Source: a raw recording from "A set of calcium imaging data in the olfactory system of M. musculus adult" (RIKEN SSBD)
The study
In vivo two-photon GCaMP imaging of sensory neurons, their axon terminals in glomeruli, and mitral/tufted (M/T) cells in adult mice, comparing activity during nasal airflow (natural breathing, artificial sniffing or continuous flow) and during odors at several dilutions.

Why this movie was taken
It is one recording of many in that comparison, here a tracheotomized mouse given butyric acid 1:100 (name and dilution inferred from the file label) for 12 s under artificial sniffing, about 0.6 s per cycle (inferred). The indicator is GCaMP3 in M/T cells, probably dendrites in glomeruli (inferred); no structure is labelled. Both panels show the same 433 x 24 µm strip, 0.66 µm per displayed pixel. Top: gray fluorescence, fixed contrast, lightly smoothed. Bottom: blurred dF/F against the mean of 48-53 s; black no change, red +30%, yellow +80%, white +150% or more, blue -25%, cyan -50%. There are 276 frames, 0.101 s apart, each the mean of 3 scans, covering 48.0-75.9 s of an 81 s recording. Stimulus times were not recorded; onset near 55 s is inferred from sampled trials of the series, so the end would be near 67 s. No motion or bleaching correction; detector offset not subtracted.

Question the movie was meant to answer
Does M/T fluorescence change around the odor exposure, and if so where along the strip, in which direction, with what time course, and with any rhythm at the sniff cycle?

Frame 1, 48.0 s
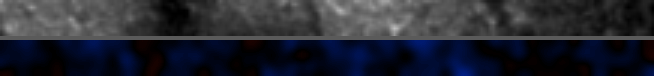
Mitral and tufted cells are the output neurons of the olfactory bulb. In mice, each sends its apical dendrite into a single glomerulus, where axons of sensory neurons sharing one odorant receptor release glutamate onto it. Depolarization opens calcium channels, and GCaMP3 brightens as it binds the calcium that enters. Periglomerular and granule cells inhibit the same neurons, so an odor can either raise or lower their calcium. Airflow matters too: it delivers odor in pulses, and many sensory neurons also respond to its mechanical pressure. Tracheotomy separates breathing from nasal flow, so the artificial sniff sets the rhythm here, and the butyric acid to come tests how odor drive adds to it.

The cells are now at rest, before the inferred odor onset. The resting indicator fills broad, mottled territories, probably dendritic tufts of neighboring glomeruli, divided by a dim gap that may be a vessel or tissue with little indicator. Calcium sits at or slightly below its 48-53 s mean across most of the strip, with only faint, scattered patches above it. This could be a low phase of the sniff cycle, but noise or slight movement would look similar, and one frame cannot show a rhythm.

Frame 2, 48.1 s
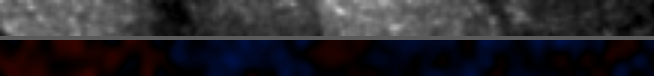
The mitral and tufted cells are still at rest, but calcium in the broad territory before the dim gap has moved from slightly below its 48-53 s mean to slightly above it. Most of the tissue beyond the gap stays at or a little below its mean, apart from a small raised patch in the middle of the strip and fainter ones near the far end. The shift is well under 30% and has lasted only one frame, so it does not yet count as a response.

That the shift stops near the gap would fit a glomerulus acting as a unit: sister cells share one set of sensory axons and excite one another through dendritic coupling, so their tufts tend to rise together. An artificial sniff could be pushing this glomerulus earlier or harder than its neighbors. Slight tissue movement or noise could do the same. If airflow is the cause, the rise should return about every 0.6 s.

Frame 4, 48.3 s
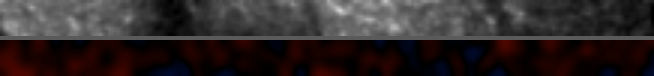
Mitral and tufted cell calcium has now edged above its 48-53 s mean along most of the strip, still before the inferred odor. The territory before the dim gap stays slightly raised, while the tissue beyond it, below its mean 0.2 s ago, has moved patchily to or above it, leaving a few low spots. This weakens my earlier idea of one glomerulus acting alone: the cells may share a rise that reached the first territory about one frame sooner.

A sniff would probably act this way, because one pulse of airflow reaches many receptor types together, and glomeruli often differ in phase. GCaMP3 is slow, with a decay lasting a large part of a 0.6 s cycle or longer, so it would blunt any sniff rhythm into a small ripple like this. The change is still well under 30%, however, and fine texture shifts slightly between frames, so tissue movement remains a rival. A fall and repeat on the sniff cycle would favor airflow.

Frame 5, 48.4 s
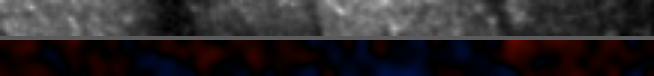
The mitral and tufted cells are still at rest, and the slight strip-wide rise is now ebbing unevenly. Calcium in the bright middle territory has already fallen about 2% below its 48-53 s mean, and in the first territory it has dropped from about 4% above its mean to about 1%. The dimmer tissue beside the gap and the far territory are still about 2% above theirs.

These steps are small, only about twice the random flicker of a whole territory, so this frame alone proves little. But GCaMP3 could follow a fall of this size: in beating heart cells its fluorescence decayed in about 0.2 s (PMC4630588). Sensory drive lapsing between sniffs, with glomeruli at slightly different phases, would look like this. Slight tissue movement remains a rival, and 0.4 s is less than one inferred cycle and cannot show a repeat.

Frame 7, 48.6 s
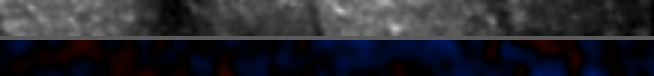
The mitral and tufted cells remain at rest, but calcium in the bright middle territory has now stayed below its 48-53 s mean for three frames, about 0.2 s, reaching about -6% at 48.5 s. Most of the strip dipped with it then, by 2-3%. The first territory has since returned to a patchy mix around its mean, while much of the middle stays low.

A dip this long, and several times deeper than the random flicker of a whole territory, is hard to put down to noise. The strip was also low at 48.0 s, roughly one inferred sniff cycle ago. The cells could be losing calcium between air pulses, when sensory drive is weakest, with glomeruli recovering at different phases. But a small shift in focal depth would also dim tissue together, and one return cannot establish a rhythm.

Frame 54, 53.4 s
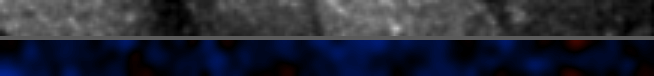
The mitral and tufted cells are still at rest before the inferred odor, but a sniff rhythm is now clear. Since 48 s their calcium has risen and fallen about every 0.6 s, through some nine cycles, by about 5% either side of the mean in the middle territory and 2-4% elsewhere. There is no sustained rise or suppression, and at 53.4 s the whole strip is in a trough.

The order within a cycle also repeats. The middle and first territories rise almost together, the far territory follows by about 0.04 s and the dimmer tissue beside the gap by about 0.1 s. The repeat rules out noise and matches the inferred sniff. Airflow is probably driving sensory axons in several glomeruli at slightly different phases; in other mice, sensory terminals and mitral and tufted cells follow the sniff without odor, and part of that drive is thought to be mechanical (PMC7378796).

The fall from crest to trough takes 0.2-0.3 s, within reach of GCaMP3. Focal movement may still add to it, though one shared displacement would not by itself make one territory lag. This ripple is the background for judging any odor response.

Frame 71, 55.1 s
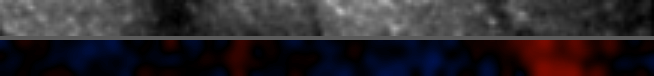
Mitral and tufted cells in the dim far territory may now be starting to respond to butyric acid. Their calcium, near its mean at 55.0 s, rises one frame later to about +10%, above any crest it has reached since 48 s, while the first and middle territories are a few percent below their means.

The timing also differs from the sniff ripple. In the cycle just past, the far territory rippled like its neighbors: it fell to about -7% at 54.7 s and returned to +2% by 54.9 s, a swing close to the middle's, which troughed at 54.6 s and peaked at 54.8-54.9 s. Now it climbs while they sink toward their next trough. A focal shift should not so strongly favor one territory.

Odor reaching sensory neurons whose receptor binds the acid would probably excite just their glomerulus. In other work, glomeruli most sensitive to carboxylic acids cluster in one region of the dorsal bulb (PMC9352350). The timing matches the inferred onset, but one frame is not enough: an odor response should persist or grow over coming sniffs.

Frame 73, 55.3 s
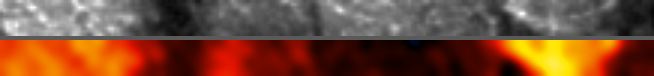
Mitral and tufted cells are now clearly responding, almost certainly to butyric acid. Calcium in the far territory climbs from a faint rise at 55.1 s to about +50% one frame later and roughly +80% now. The first territory starts about 0.1 s later, going from slightly below its mean to about +50%. A patch between the dim gap and the middle reaches about +30%, while the bright middle territory only returns to its mean.

The far onset was therefore real, but several glomeruli are recruited. The staggered start probably reflects receptors with different sensitivity to the acid: better-matched sensory axons reach firing threshold sooner as odor builds in the nose. The rise stops sharply at a curved rim of bright processes in the far territory, as expected if tufts are confined to one glomerulus. The middle probably gets weak input, or excitation balanced by inhibition. Focal movement could hardly skip it while raising both sides. Whether the response follows each sniff remains open.

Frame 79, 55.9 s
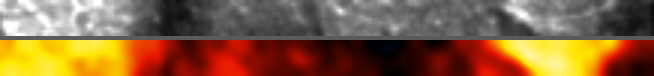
Mitral and tufted cells now show two response modes. In the first territory, calcium follows what looks like the sniff: it peaks near +65% at 55.4 s, halves to about +30-35% by 55.7 s, then climbs to roughly +80% now, higher than before. The patch beyond the dim gap swings more weakly and later, still at its low at 55.8 s when the first territory is already climbing. The far territory dips only to about +75% at 55.7 s and now exceeds +95%.

The spacing fits the inferred 0.6 s cycle, so odor is probably arriving in pulses, with sensory drive to the first glomerulus lapsing between them. Slow indicator decay alone cannot explain the far territory's high baseline, because the same GCaMP3 falls quickly in the first. More likely, better-matched receptors keep that glomerulus driven between sniffs, perhaps helped by lasting excitation among its sister cells.

The middle territory slips slightly below its mean at 55.6-55.8 s, then recovers. That resembles its resting ripple, so it is not yet evidence of odor inhibition. Focal movement may add to these shared dips, and one cycle needs repeating.

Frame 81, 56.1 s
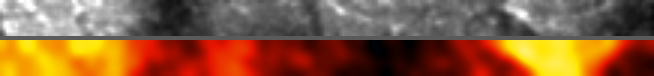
The first and far glomerular territories have both passed the crest of their second odor-driven swing. The far one turned first: its mitral and tufted cell calcium peaked above +95% at 55.9 s and has eased across the territory to about +83%. The first held near +80% through 56.0 s, then slipped patchily to about +65-70%. Its crest comes about 0.6 s after the one at 55.4 s, supporting one pulse of excitation per sniff. The fall probably begins as sensory release wanes between pulses, perhaps hastened by periglomerular inhibition.

The patch beyond the dim gap is still climbing, from about +25% at 55.9 s to about +35%, while its two stronger neighbors fall. Stray light from the first territory, or a focal shift dimming everything together, would not produce that. The patch may belong to another glomerulus with less sensitive receptors, whose input arrives later in each sniff; its lag at rest suggests it is also simply a late-phase glomerulus.

The middle stays within about 10% of its mean, so weak or balanced input still fits.

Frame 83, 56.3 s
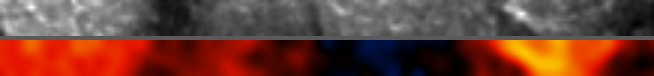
The glomeruli have entered the trough between sniffs one after another, and this time the far territory falls strongly too. Its mitral and tufted cell calcium, the first to turn down, has dropped from above +95% at 55.9 s to about +55%. The first territory goes from about +65-70% to +35% in 0.2 s, and the patch beyond the dim gap, last to turn, from about +35% to +20%. The "plateau" was therefore really a train of sniff pulses on a high baseline.

The low comes about 0.6 s after the one near 55.7 s, giving the repeat I wanted and favoring pulsed sensory release. The far glomerulus probably keeps more drive between pulses.

The middle again dips to its mean or slightly below, as in the last trough. Lateral inhibition could do this, but so could the resting ripple. A shared focal shift may contribute, but it would not make three territories turn down in sequence, and the first territory's larger proportional loss also argues against uniform dimming.

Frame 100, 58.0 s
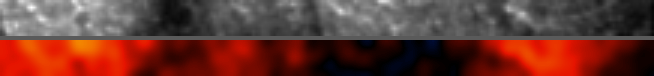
Over the last three sniffs, the far glomerulus has lost much of its sustained drive, while the first territory keeps responding to each pulse. Far mitral and tufted cell calcium now crests at about +60%, down from above +95%, and sinks to about +30-35% in the troughs, down from +55%. The first territory has softened only a little: its crests have settled from about +80% to +65%, and its troughs stay near +30%. Bleaching or slow drift should not favor one glomerulus so strongly. Sensory neurons there may be adapting to near-continuous activation, or periglomerular inhibition may be reducing release from their axons. In other mice, habituation to a 30 s odor appeared to arise mainly in the sensory neurons, because glomeruli still answered stimulation of the olfactory nerve (PMC4585128).

Within the latest sniff, the far territory rises first, at 57.6 s, the first territory one frame later, and the patch beyond the dim gap peaks last, at 57.8-57.9 s. That order matches the odor onset and fits better-matched receptors firing sooner. The middle dips slightly, then rises to about +8%, showing a sniff ripple but no sustained suppression. The fast shared falls may still include focal movement.

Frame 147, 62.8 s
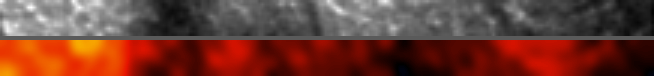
The far glomerulus has kept adapting and now responds mostly in pulses, while the first territory has held steady for about 5 s. Far mitral and tufted cell calcium crests near +40% and sinks to about +12-15%, against +60% and +30-35% earlier. Its swing per sniff has hardly changed since then, at about 26-28%, so mainly the drive between pulses has been lost. Sensory neurons there have probably become less sensitive, firing only when odor peaks, though stronger presynaptic inhibition could do the same. Falling odor supply seems unlikely, because the first territory still swings from roughly +27% to +65-70%.

The order within a sniff survives adaptation: the far territory rises at 62.4 s, the first mainly a frame later, and the patch beyond the dim gap last, still raised at 62.8 s. The middle is being recruited slowly. Its crests have grown from about +8% to +15% and its troughs now stop at or just above its mean, which argues against sustained suppression, though scattered light from its bright neighbors is too early and too fast-adapting to explain the growth. Focal movement may contribute to the shared fast falls.

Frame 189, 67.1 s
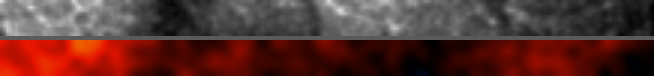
The glomeruli are still being driven by butyric acid up to about its inferred end, and adaptation in the far glomerulus has nearly levelled off. Far mitral and tufted cell calcium still sinks to about +13% between sniffs, as at 62.8 s, and crests only a little lower, near +36%. Its receptors probably now signal mainly the peak of each odor pulse, with little left to lose between pulses. The first territory swings from about +21% to +56%, down from crests of +65-68% near 63 s, so it may be adapting too, only later and less.

The firing order also holds. The far territory jumps within one frame at 66.7 s, the first crests at 66.8-66.9 s, and the patch beyond the dim gap reaches its weaker peak, about +20%, at 67.0 s, while the other two are already falling. A focal shift alone would hardly produce those opposite changes. The decline at 67.1 s arrives on the sniff schedule, so it does not yet show odor offset; a missing next pulse would.

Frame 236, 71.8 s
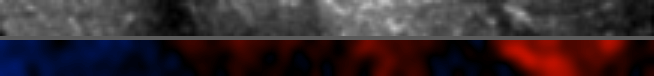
The odor drive has ended in both glomeruli, and the far one has since fallen silent and begun pulsing again. The pulse due at about 67.3-67.5 s never arrives. Mitral and tufted cell calcium in both territories decays to its pre-odor mean by about 67.6 s, which puts offset about 12 s after the 55.1 s onset, matching the exposure. The far glomerulus then shows no more than its resting ripple, around or slightly below its mean, until about 69 s. From 69.2 s its pulses return and grow with each sniff, cresting near +9%, +15%, +21%, +26% and, at 71.6 s, +30%.

That silent gap argues against lingering acid simply holding the response up. Sensory neurons could be regaining sensitivity while traces of acid remain, or odor exposure could have left the glomerulus more responsive to airflow or released it from inhibition. In other mice, mitral and tufted glomeruli show post-odor activity that sensory adaptation alone does not explain (PMC13066794).

The first territory sinks to roughly 10% below its mean and loses most of its resting ripple, while the middle still ripples up to about +12%. Sensory neurons too adapted to follow airflow would probably explain both; in other work, suppressed mitral and tufted calcium nearly always came with reduced glutamate input (PMC8059884). Lingering inhibition or hyperpolarization remains possible, and focal drift could lower the baseline too.

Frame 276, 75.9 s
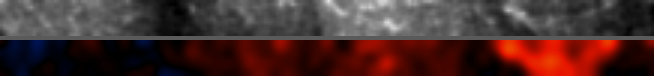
The far glomerulus's renewed pulsing has stopped growing but persists almost 9 s after the inferred odor end, while the first is recovering toward rest. Far mitral and tufted cell calcium has crested near +30% at every sniff since 71.6 s, sinks to about +8% at 75.6 s and crests again at 75.8-75.9 s. Before odor it rippled too, but only about a third as strongly.

Its timing has also changed: during odor it led the middle by about 0.1 s, but now the two rise almost together, as they nearly did at rest. That makes airflow drive enhanced by the odor exposure a real candidate. Sensory neurons recovering while slowly clearing acid drives them weakly would also fit, since weak odor drive can act later in the sniff. Simple washout would shrink the pulses, and they have not shrunk.

In the first territory, the undershoot has roughly halved and a faint ripple has returned, near the mean at the latest crest and below it between crests. That favors a temporary after-effect, such as adaptation or inhibition, over lasting focal drift. The middle swings from slightly below its mean to about +12%, and the patch beyond the gap still lags. Weak ripples shared this widely may include movement; the far pulse is too large and confined for movement alone.

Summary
Mitral and tufted cells pool input from sensory axons in a glomerulus, and their calcium reports the balance of that drive and local inhibition. From 48 to 55 s they stayed near baseline with a small, ordered ripple every 0.6 s. The far territory then rose at 55.1 s and the first at 55.2 s, reaching about +95% and +80% by 55.9-56.0 s. A patch beyond the dim gap responded more weakly and latest in each cycle; the bright middle was recruited only slowly, its crests growing to about +15%. Excitation came in pulses about 0.6 s apart, the far glomerulus leading. It initially stayed high between pulses, but its troughs fell from +55% at 56.3 s to about +13% by 62.8 s, probably through sensory adaptation or presynaptic inhibition. The pulse due near 67.4 s was missing, and both strong territories returned to their means by 67.6 s. The first then undershot by about 10% and largely lost its ripple, recovering only near 75 s. The far glomerulus was quiet until about 69 s, then pulsed again with growing strength, levelling at +30% from 71.6 s to the end.

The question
The movie answers it well for place, direction and time course. Fluorescence rises strongly in the first and far territories, weakly in the patch, and little in the middle; 48.6 and 55.9 s show the contrast. Pulsing from 55.1 s to the missing pulse near 67.4 s matches the stated 12 s exposure. A rhythm near 1.66 Hz is present before, during and after odor. Three other trials of the same strip show the same ripple, onset, adaptation, undershoot and delayed return, so these are not chance movements of one trial. The first territory's undershoot is the only lasting decrease. Without a stimulus or sniff trace, onset, offset and absolute phase remain inferred, and without a blank-air trial an effect of odor delivery itself is not excluded. Movement in depth could still add to the weak ripples, and unsubtracted offset makes amplitudes hard to compare between territories.

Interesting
1. The far glomerulus falls silent after odor, then starts pulsing again about 2 s later and grows over five sniffs (69.2-71.6 s). Recovery of sensory neurons facing residual acid, odor-enhanced airflow responses, or release from inhibition could cause it. I am confident in the gap and return, which repeat across trials, but not in the cause. Measure nasal odor with a photoionization detector, pause sniffing or switch to continuous flow after offset, and compare dilutions and blank air.

2. Odor changes the far glomerulus's timing as well as its size: it lags the middle by about 0.04 s at rest, leads it by about 0.1 s during odor and nearly coincides with it afterwards. It also loses drive between sniffs but keeps its pulses, which could preserve sniff timing while discarding steady background. I am confident of both changes, unsure of their site. Image sensory axon calcium and glutamate release under the same sniffs, with and without GABA-B block.

3. The first territory falls about 10% below baseline and stops following airflow while its neighbors still ripple (71.8 s). Adapted sensory input would explain both; lateral inhibition or intrinsic hyperpolarization could contribute. I am fairly confident of the undershoot, less of its cause. Repeat with motion correction and a calcium-insensitive label, record membrane potential, and silence local interneurons.

